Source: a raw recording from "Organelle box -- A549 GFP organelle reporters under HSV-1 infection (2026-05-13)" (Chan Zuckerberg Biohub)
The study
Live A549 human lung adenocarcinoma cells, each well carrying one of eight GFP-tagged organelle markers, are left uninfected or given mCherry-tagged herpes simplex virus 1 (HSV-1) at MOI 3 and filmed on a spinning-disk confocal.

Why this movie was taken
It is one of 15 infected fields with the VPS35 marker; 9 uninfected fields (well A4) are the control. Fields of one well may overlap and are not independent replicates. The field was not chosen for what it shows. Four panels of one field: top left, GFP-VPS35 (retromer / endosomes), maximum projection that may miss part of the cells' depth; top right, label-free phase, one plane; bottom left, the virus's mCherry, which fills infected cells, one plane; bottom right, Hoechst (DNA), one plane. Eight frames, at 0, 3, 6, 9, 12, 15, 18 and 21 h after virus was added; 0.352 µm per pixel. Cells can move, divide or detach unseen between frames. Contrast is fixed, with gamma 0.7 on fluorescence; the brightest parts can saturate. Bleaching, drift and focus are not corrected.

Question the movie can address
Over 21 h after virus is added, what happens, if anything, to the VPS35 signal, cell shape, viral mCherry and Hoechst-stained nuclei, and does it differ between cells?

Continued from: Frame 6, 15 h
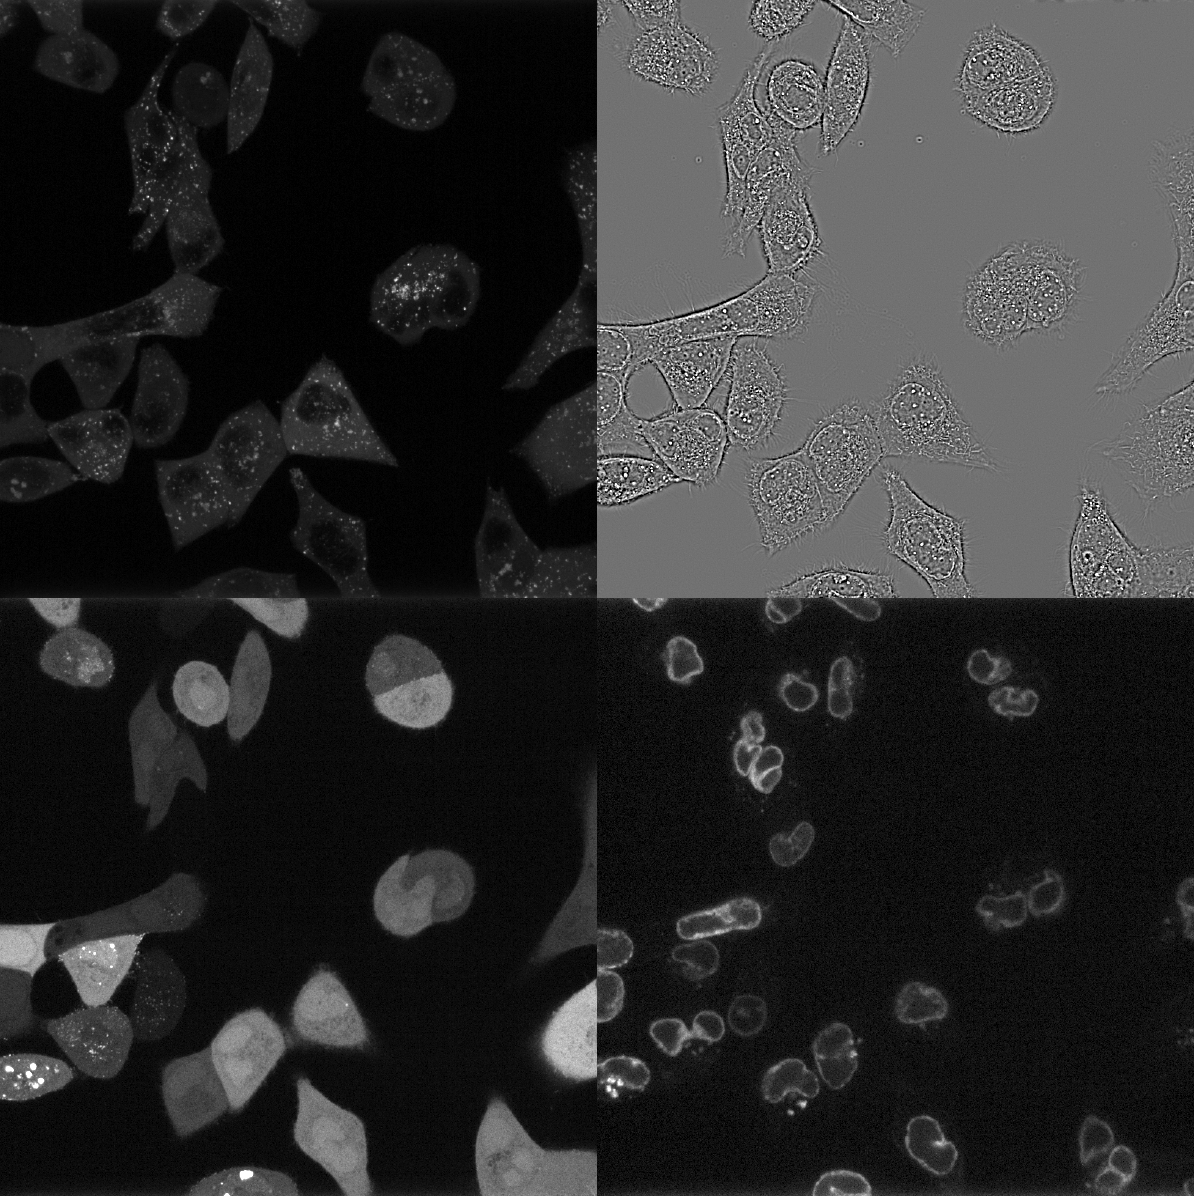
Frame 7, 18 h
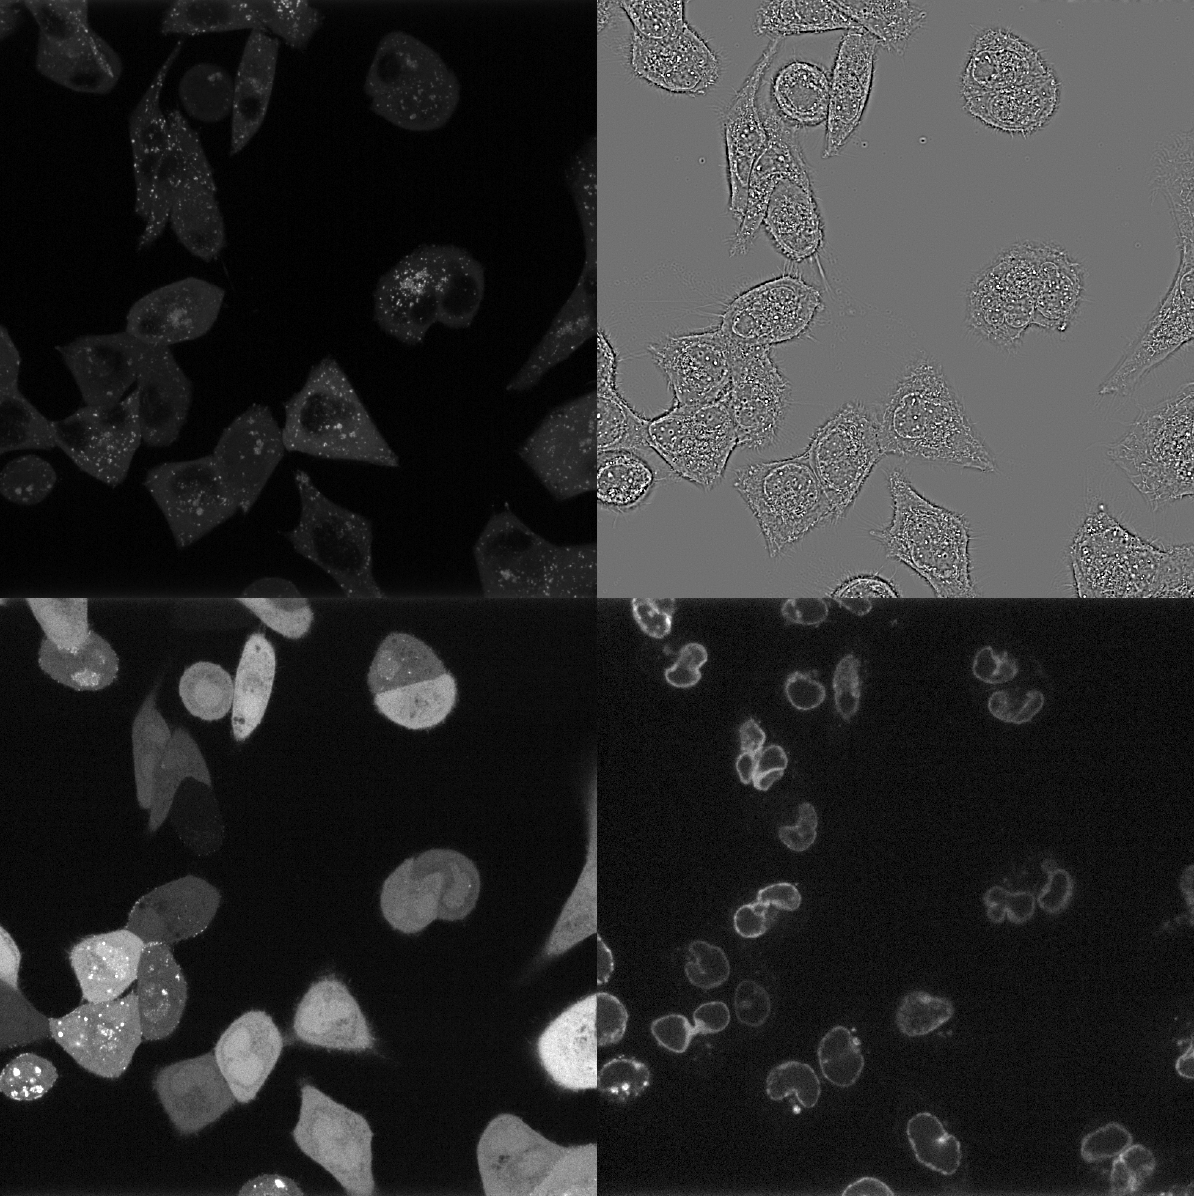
Late infections catch up between 15 and 18 h, while many early expressers hold nearly steady. In the left island, the cell with two rimmed DNA bodies and its oval neighbour gain diffuse mCherry, so they are probably making reporter themselves; uptake from neighbours alone would poorly explain this rise. Their granules also become larger and brighter, perhaps as lysosomes fuse or load reporter, though no lysosomal marker tests that. The lowest cell of the upper island now faintly crosses detection, and the elongated cell beside the steady round one brightens about threefold, so plateaus are cell-specific.

The long band-shaped cell loses its leftward extension and contracts to an oval. Its nucleus goes from a bar to two lobes, probably folding as the cell shortens, and its VPS35 gathers in a compact patch. Two granule-rich cells at the field's edges also round up.

Retromer largely leaves scattered endosomes in one cell: the brighter half of the pair beside the triangular cell loses most of its puncta, turns diffuse with little nuclear exclusion, and keeps a few coarse bodies. Its dimmer partner stays punctate, so the change is cell by cell. The centre-right cluster persists, and the triangular cell has a few coarse bodies beside its nucleus among small scattered puncta, perhaps enlarged endosomes. No cell visibly lyses.

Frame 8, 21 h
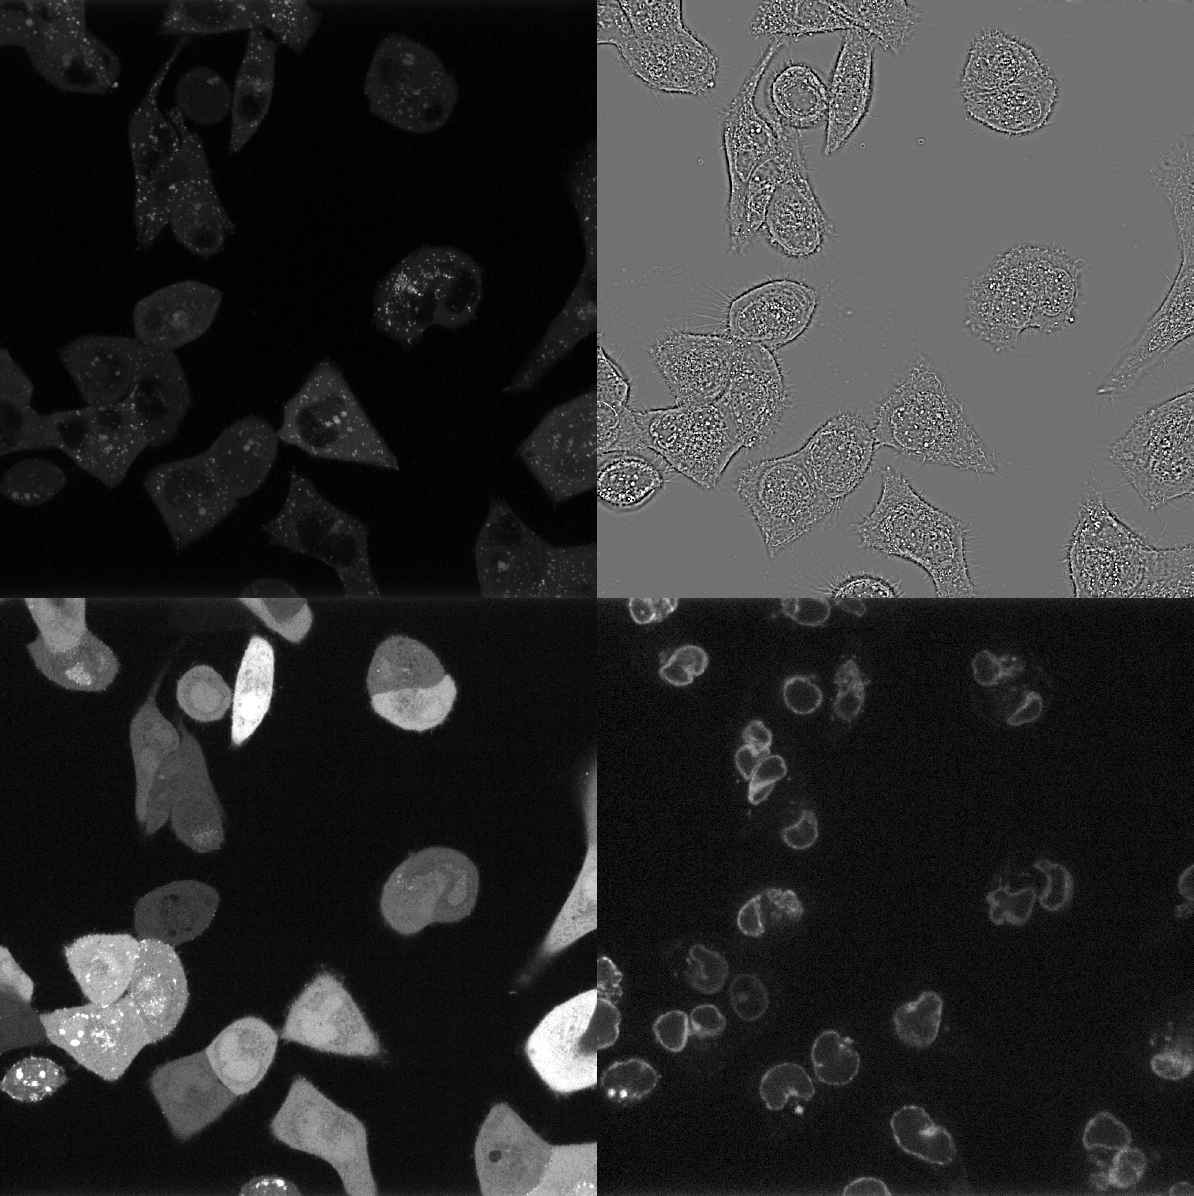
Late infections keep building between 18 and 21 h, and no cell visibly lyses. In the left island, the oval neighbour's diffuse mCherry climbs close to that of the cells it touches, and the lowest cell of the upper island goes from barely detectable to near its neighbour's level, consistent with their own viral expression, just started later. The elongated cell brightens toward saturation, while the brighter centre-right cell and the triangular cell hold nearly steady. The former band-shaped cell stays dim despite its oval shape and rimmed DNA, so contraction and nuclear change still do not predict reporter output.

Retromer changes little in pattern over these hours. The former band-shaped cell's VPS35 patch dims, and the centre-right cluster loosens only partly, spreading along the nucleus. The cell that turned diffuse at 18 h stays diffuse around a few coarse bodies, and the triangular cell keeps its coarse juxtanuclear bodies, so these look like lasting states.

VPS35 continues its slow dimming. Since 0 h its mean signal has halved, against a loss of about 27–30% in uninfected fields, and puncta density has more than halved where uninfected cells keep most of theirs. Bleaching alone therefore does not explain the decline; in other work HSV-1 shuts off host mRNA and transcription (PMC7925104), one possible cause.

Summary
HSV-1 delivers its genome to the nucleus, and the infected cell then makes viral proteins; VPS35 reports retromer, which sorts cargo on endosomes. At 0 and 3 h no cell filled with viral mCherry. Between 3 and 6 h the islands contracted, cell cover falling from 47% to 30% of the field, a few cells expressed faint mCherry, and some nuclei moved Hoechst to the rim, probably as viral replication compartments displaced chromatin. By 9 h most scored nuclei were rimmed. mCherry rose and spread from 9 to 12 h; from 15 to 21 h late starters caught up, while several early expressers levelled off. Nearly all traceable cells were positive by 21 h, at very different levels. Some rounded cells re-spread while expressing, but islands never re-formed. Retromer stayed on puncta in most cells, with fewer puncta; it clustered beside the nucleus in a few, formed coarse bodies in others and turned mostly diffuse in some. No cell visibly lysed.

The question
The movie, read against three uninfected fields, answers most of it. mCherry rises asynchronously (6–21 h) and stays absent in controls. Rims appear in about half to two-thirds of scored nuclei from 9 h, against about a tenth or fewer in controls. Cell cover falls from 50% to 27%, while control cells spread from about 60% to 79–90% and show mitotic figures. Mean VPS35 halves and puncta density falls by more than half; controls lose 27–30% of signal and 10–15% of puncta density. Two other infected fields behave alike, so contraction, rims and retromer decline go with infection, though each condition is one well. VPS35 pattern is not uniform: puncta stay scattered with late coarse bodies in the triangular cell, cluster in the centre-right cell (12–21 h, loosening at the end), turn diffuse by 18 h in one cell of the pair beside the triangular cell, and are already sparse by 6–9 h in the upper round cell. Lost VPS35 protein, release from membranes and altered endosomes cannot be separated here.

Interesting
1. Chromatin rims precede reporter. The lowest upper-island cell was rimmed at 12 h, dark through 15 h and detectable only at 18 h; such rims are rare in uninfected cells. Replication may begin well before reporter accumulates, or mCherry may be a late readout. Moderately sure; test by staining ICP4 and ICP8 in cells tracked live.

2. Reporter granules can appear before strong diffuse mCherry. Two left-island cells had granules over weak signal at 15 h, then brightened by 21 h; the left-edge granular cell carried Hoechst specks from 0 h. Lysosomes may store mCherry or take up neighbours' material. Low confidence; test with LAMP1 or LysoTracker, and by co-culturing infected and uninfected cells.

3. Infected neighbours remodel contacts without mixing. The centre-right boundary was nearly straight at 9 h, bent at 12 h and hooked from 15 h, with the dimmer cell's mCherry-rich nucleus becoming a crescent inside the hook. One cell may be wrapping or pushing into another, or they may overlap in depth. Sure of the shape, unsure of the cause; test with membrane and actin labels in three dimensions.

